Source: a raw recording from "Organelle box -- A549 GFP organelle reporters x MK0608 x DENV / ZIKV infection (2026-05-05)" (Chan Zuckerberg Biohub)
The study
Live human lung adenocarcinoma cells (A549), each well carrying one GFP organelle marker and one mCherry virus reporter, are imaged with or without dengue or Zika virus, and with MK-0608, an inhibitor of viral genome replication, or its solvent DMSO.

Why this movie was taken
It is one of 16 fields of an uninfected well given 30 µM MK-0608, a drug-only control beside uninfected DMSO and Zika DMSO wells. Top left: GFP-SEC61B, marking endoplasmic reticulum (maximum projection, perhaps not the cells' whole depth). Top right: label-free phase, one plane. Bottom left: mCherry pAL17, a Zika translocation sensor; from general knowledge, not the record, such sensors sit in the endoplasmic reticulum and enter the nucleus once cut by viral protease. Bottom right: merge, GFP green, mCherry magenta. Spinning-disk confocal, 0.353 µm per pixel. Four frames, at 0, 6, 12 and 18 h after the first; cells can move, divide or detach unseen between them. Fluorescence is reduced in size, with gamma 0.7 and fixed contrast; the brightest parts can saturate. Bleaching, drift and focus are uncorrected. Fields of one well may overlap and are not independent replicates.

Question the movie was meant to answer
Without virus but with the drug, how do the cells, the endoplasmic reticulum marker and the sensor look over 18 h, and does anything change?

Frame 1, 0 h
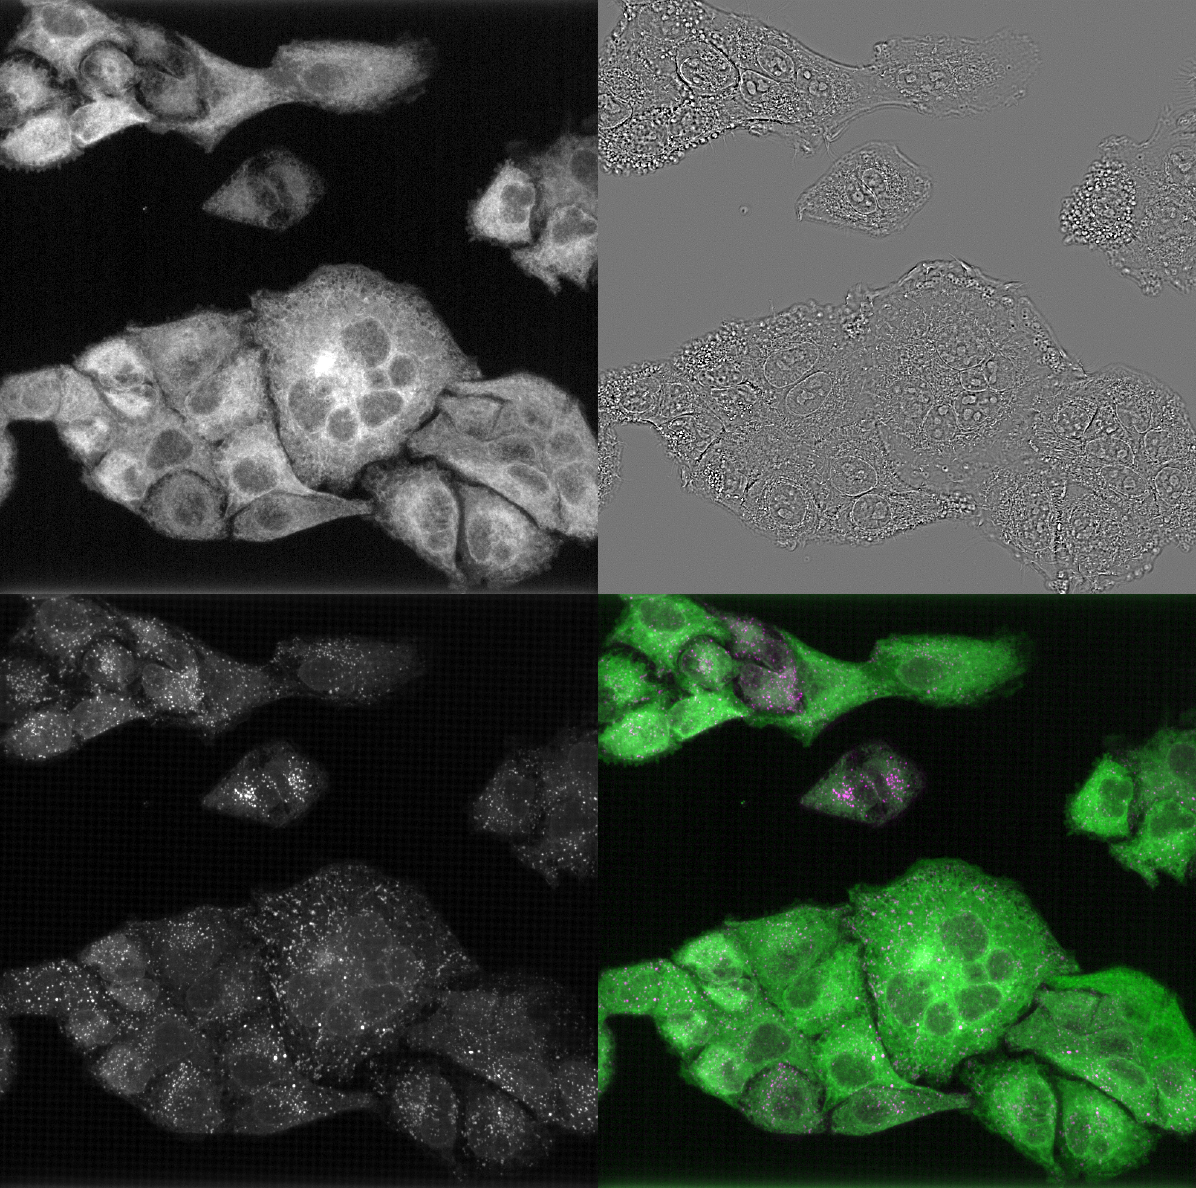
These A549 cells grow as flat epithelial islands, and their endoplasmic reticulum (ER) makes and folds secreted and membrane proteins. SEC61B belongs to the translocon, the channel that admits new proteins to the ER, so the marker fills the cytoplasm and outlines nuclei, where the ER is continuous with the nuclear envelope. Flaviviruses replicate on this membrane. MK-0608 is a nucleoside analogue that, in other work, stops the viral RNA polymerase. With no virus here, the well tests whether the drug alone disturbs the cells or trips the sensor.

At this first time point the cells look viable: they are spread and attached, with intact nuclei and nucleoli in phase. SEC61B level varies between neighbours, probably from unequal transgene expression. One giant cell holds several nuclei of unequal size around a dense patch of ER, suggesting earlier failed division or fusion; one frame cannot say which, or tie it to the drug.

The sensor shows no obvious nuclear accumulation, as expected without viral protease. Much of it sits in cytoplasmic puncta, densest beside the nuclei in the isolated low-SEC61B cell or pair. These may be lysosomes, where acid-resistant mCherry can persist, or aggregates; no marker here distinguishes them.

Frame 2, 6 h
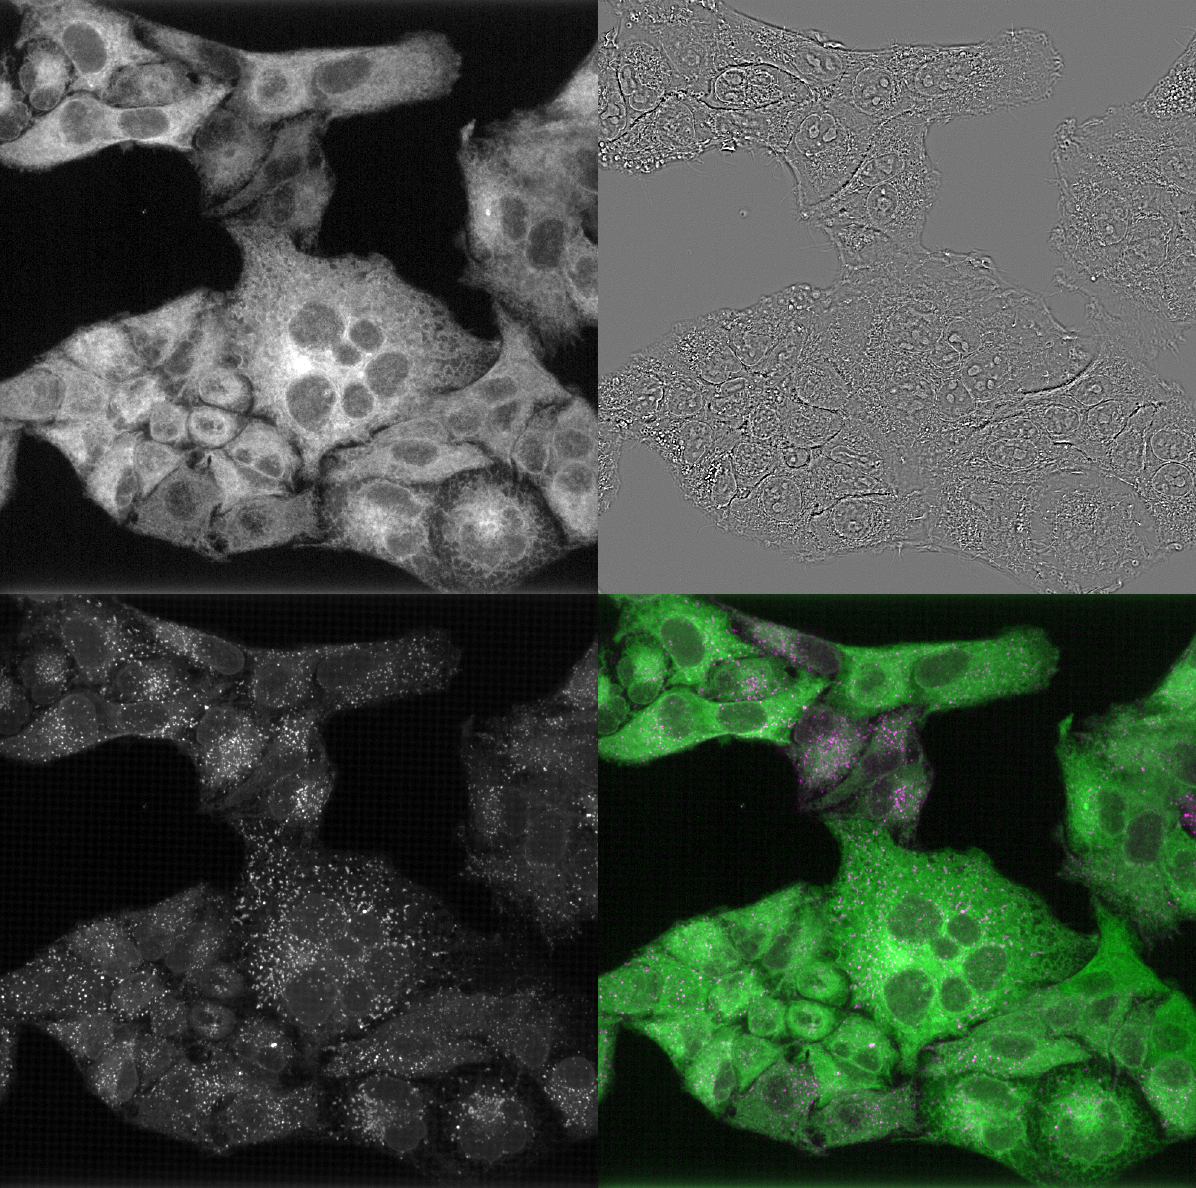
The epithelial cells keep migrating and remaking contacts under the drug, as healthy A549 cells do. Low-SEC61B cells now bridge the upper island and the giant cell. The isolated pair probably joined neighbours there, though six hours between frames leaves identities uncertain. The giant cell has drawn its upper edge into a protrusion reaching them, and the island at the right has flattened and spread, probably by actin-driven crawling. Cells now cover about 73% of the field, up from 59%.

The giant cell still holds about six nuclei around its dense ER patch, rearranged but intact, so its multinucleate state is stable here. Beside it, several cells are small and crowded, some rounded; unseen division or compression could explain this.

The ER still fills the cytoplasm and outlines nuclei, with a meshwork visible at thin cell edges. Diffuse sensor signal over nuclei is typically about three quarters of that in the adjacent cytoplasm, as at 0 h, so nothing suggests protease activity. Its puncta look more prominent in the giant cell, particularly on the protruding side, which may reflect organelle redistribution, continued accumulation or a focus change.

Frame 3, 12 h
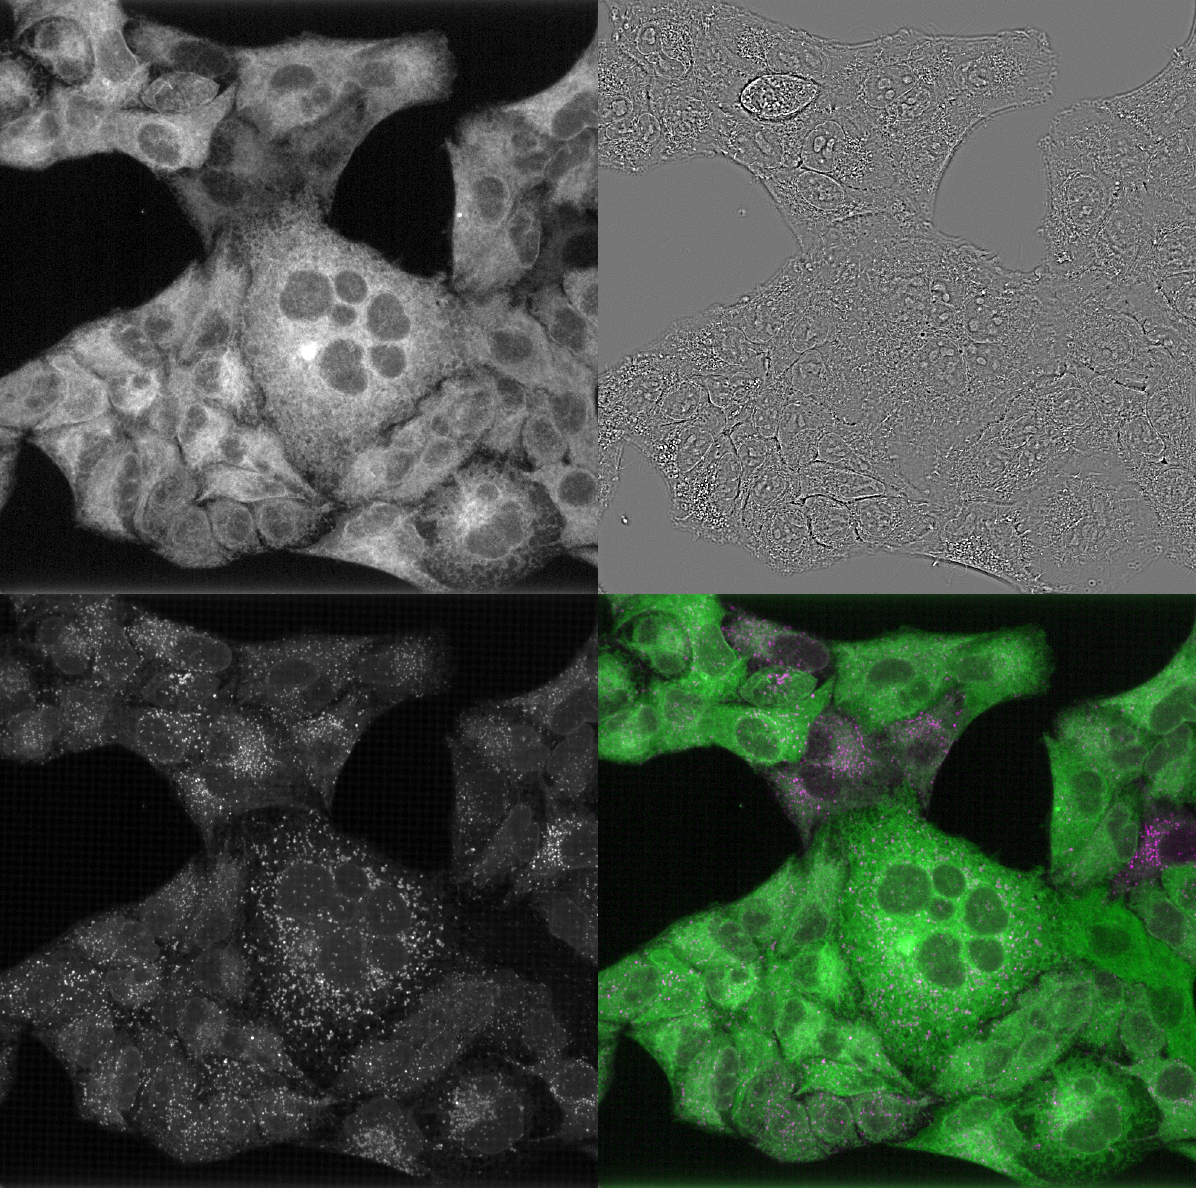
The epithelial islands are merging under the drug. Cells have closed the gap between the right-hand island and the lower sheet, making broad contacts beside the giant cell. The low-SEC61B bridging cells have spread wider, and their smooth, inward-curving free edges suggest contractile actin under tension.

The giant cell has shifted toward the bridge: its six nuclei, still in nearly the same arrangement, lie about 15 µm nearer to it. Its pointed corner beside the right-hand island has withdrawn, while on the opposite side from the bridge a tapered process of thin, meshed ER now reaches about 65 µm from the nuclei, against roughly 40 µm before, perhaps a trailing edge. Its dense ER patch has shrunk to about a third of its earlier area. Sensor puncta remain unevenly spread but now favour the trailing side, which suggests organelle redistribution.

The rounded cells beside it are no longer evident. At the lower margin, about four dimmer SEC61B cells sit where two lay; division is plausible, but migration could also explain this. A sharply outlined upper-island cell, perhaps the one outlined there at 0 and 6 h, looks more granular in phase and holds clumped sensor, perhaps from stress or lying over neighbours.

Elsewhere the ER remains continuous around intact nuclei, and the sensor shows no nuclear enrichment, so there is no widespread drug effect so far.

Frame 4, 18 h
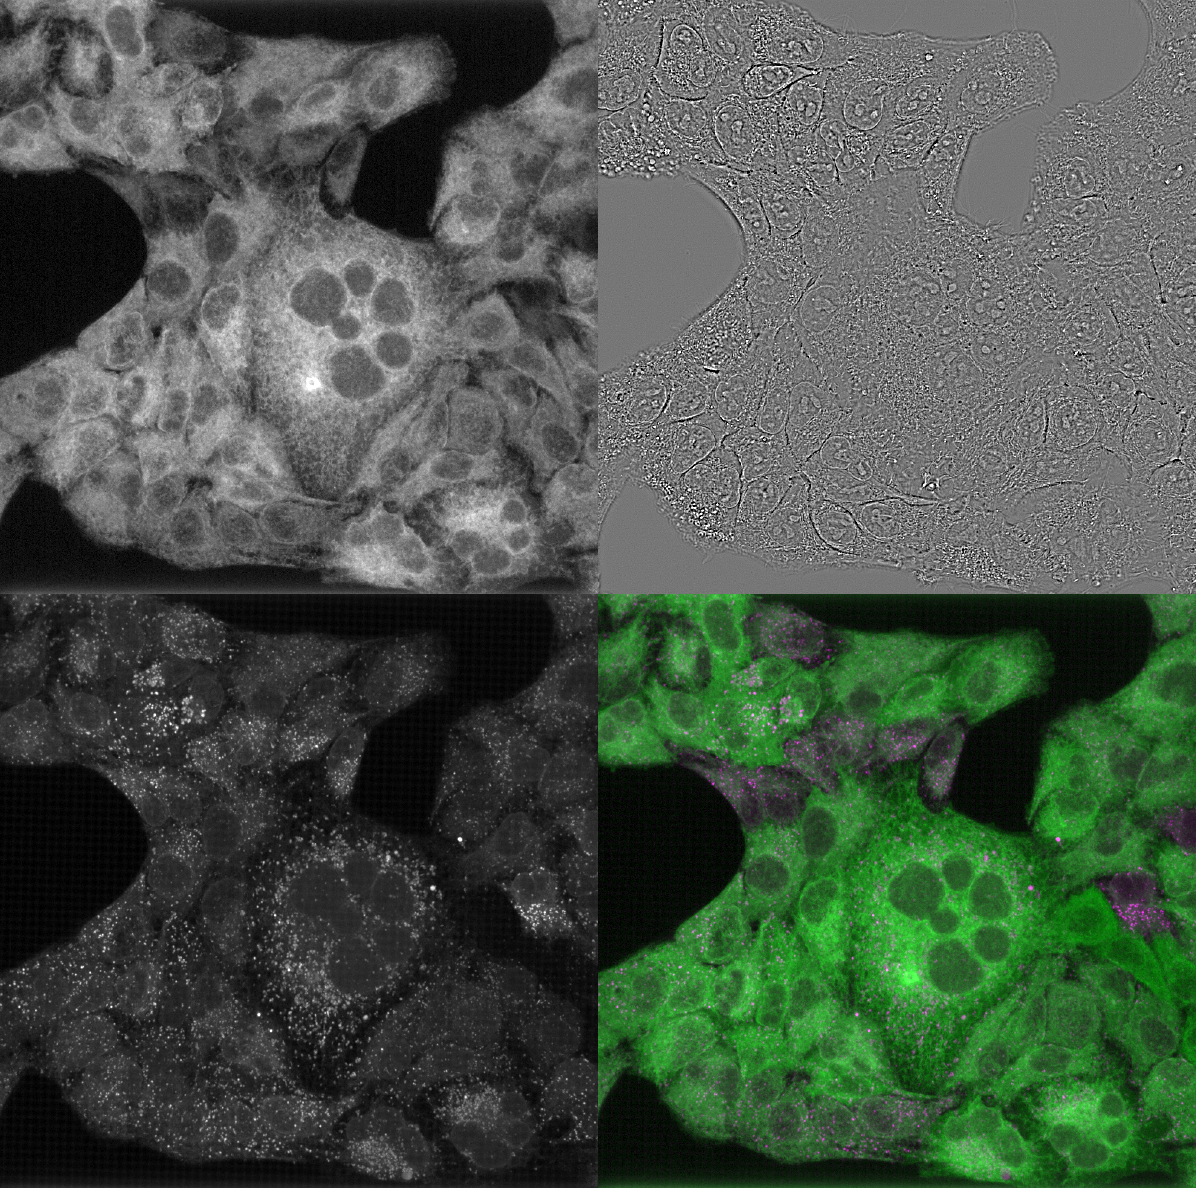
The epithelial cells keep rearranging and closing gaps under the drug, and now cover about 86% of the field. SEC61B-positive cells now line the giant cell's left flank up to the bridge, probably having crawled up from the lower sheet. About five smaller low-SEC61B cells, one a narrow spindle, occupy the bridge where roughly three broad ones lay. Division or regrouping could explain this.

The giant cell keeps its six nuclei and its tapered lower process, where the ER still thins into a visible meshwork, so this elongated shape has held since 12 h. A second large cell at the lower margin shows about four nuclei or lobes around dense ER, more than were apparent at 12 h; because several lobes could already be made out at 6 h, repositioning is likelier than new nuclear division.

Sensor puncta have become larger and clumped in the upper island, near the earlier granular cell, perhaps in swollen lysosomes or engulfed debris. A sharply outlined cell there now shows a clear nucleus with nucleoli; if it is the same cell, it did not die.

Nuclear sensor signal is still typically about three quarters of the adjacent cytoplasm, as at 0 h. Over 18 h this field shows neither widespread death nor ER collapse, but judging subtle drug effects requires the uninfected DMSO well.

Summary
A549 cells grow as cohesive, motile epithelial islands. SEC61B marks the ER, the membrane on which flaviviruses would replicate; the sensor is expected to enter nuclei only when viral protease cuts it, as a similar ER-anchored reporter does (PMC9640912). At 0 h separate islands surround an isolated low-SEC61B cell or pair and a giant multinucleate cell. By 6 h low-SEC61B cells bridge the upper island and the giant cell, which sends a protrusion toward them. By 12 h the right-hand island has merged with the lower sheet, and the giant cell has shifted toward the bridge, leaving a tapered process behind that persists at 18 h. By 18 h the remaining gaps have narrowed and more, smaller cells occupy the bridge, through division, migration or both. The ER stays continuous around intact nuclei, spreading into a meshwork where cells are thin. Sensor puncta stay mainly cytoplasmic but shift around the giant cell's nuclei, and enlarge in part of the upper island.

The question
This movie answers it largely at the level of gross effects. Cells in 30 µM MK-0608 remain attached, migrate and close gaps, covering about 59, 73, 79 and 86% of the field, without widespread death or ER collapse. Diffuse sensor over nuclei is typically about three quarters of the adjacent cytoplasm at all four times. Two uninfected DMSO fields give the same ratio (0.72 to 0.76), rising cover (73 to 88% and 57 to 76%) and a similar slight fall in SEC61B brightness of about 10%. The sensor can respond: in two Zika DMSO fields many nuclei become several times brighter than their cytoplasm by 12 to 18 h, while SEC61B gathers into dense masses, neither of which appears here. What changes is cell arrangement, crowding and puncta distribution, plus clumped puncta in the upper island. A few fields cannot exclude a modest effect on growth, and no drug-treated infected field was compared.

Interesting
1. The giant cell keeps six unequal nuclei for 18 h while still moving and changing shape. It may have left the cell cycle after failed division or fusion; persistence is clear, origin is not. It was already present at the first frame, and A549 cells can form such cells under other treatments (PMC6199859), so it cannot be tied to this drug. Nuclear-label imaging every few minutes, with EdU and DMSO controls, would test this.

2. A compact SEC61B-rich patch persists beside the giant cell's nuclei, shrinking from about 250 µm² at 0 and 6 h to about 90 to 110 µm² at 12 and 18 h, with a small dark centre at 18 h. It could be ER gathered around clustered centrosomes, or stacked membrane promoted by GFP-tagged protein; flattening of the cell may explain the shrinkage. Confidence is moderate that it is real, low on cause. Pericentrin staining and electron microscopy could distinguish these.

3. Sensor puncta become large and clumped in part of the upper island, beginning by 12 h beside a granular, sharply outlined cell and clearest at 18 h. Lysosomal build-up is possible, since mCherry persists in lysosomes (PMC3931630). Engulfment of a dying neighbour is less supported, because an outlined cell with a normal-looking nucleus is still there at 18 h; confidence is low. LAMP1 staining, a death dye and faster imaging would help.

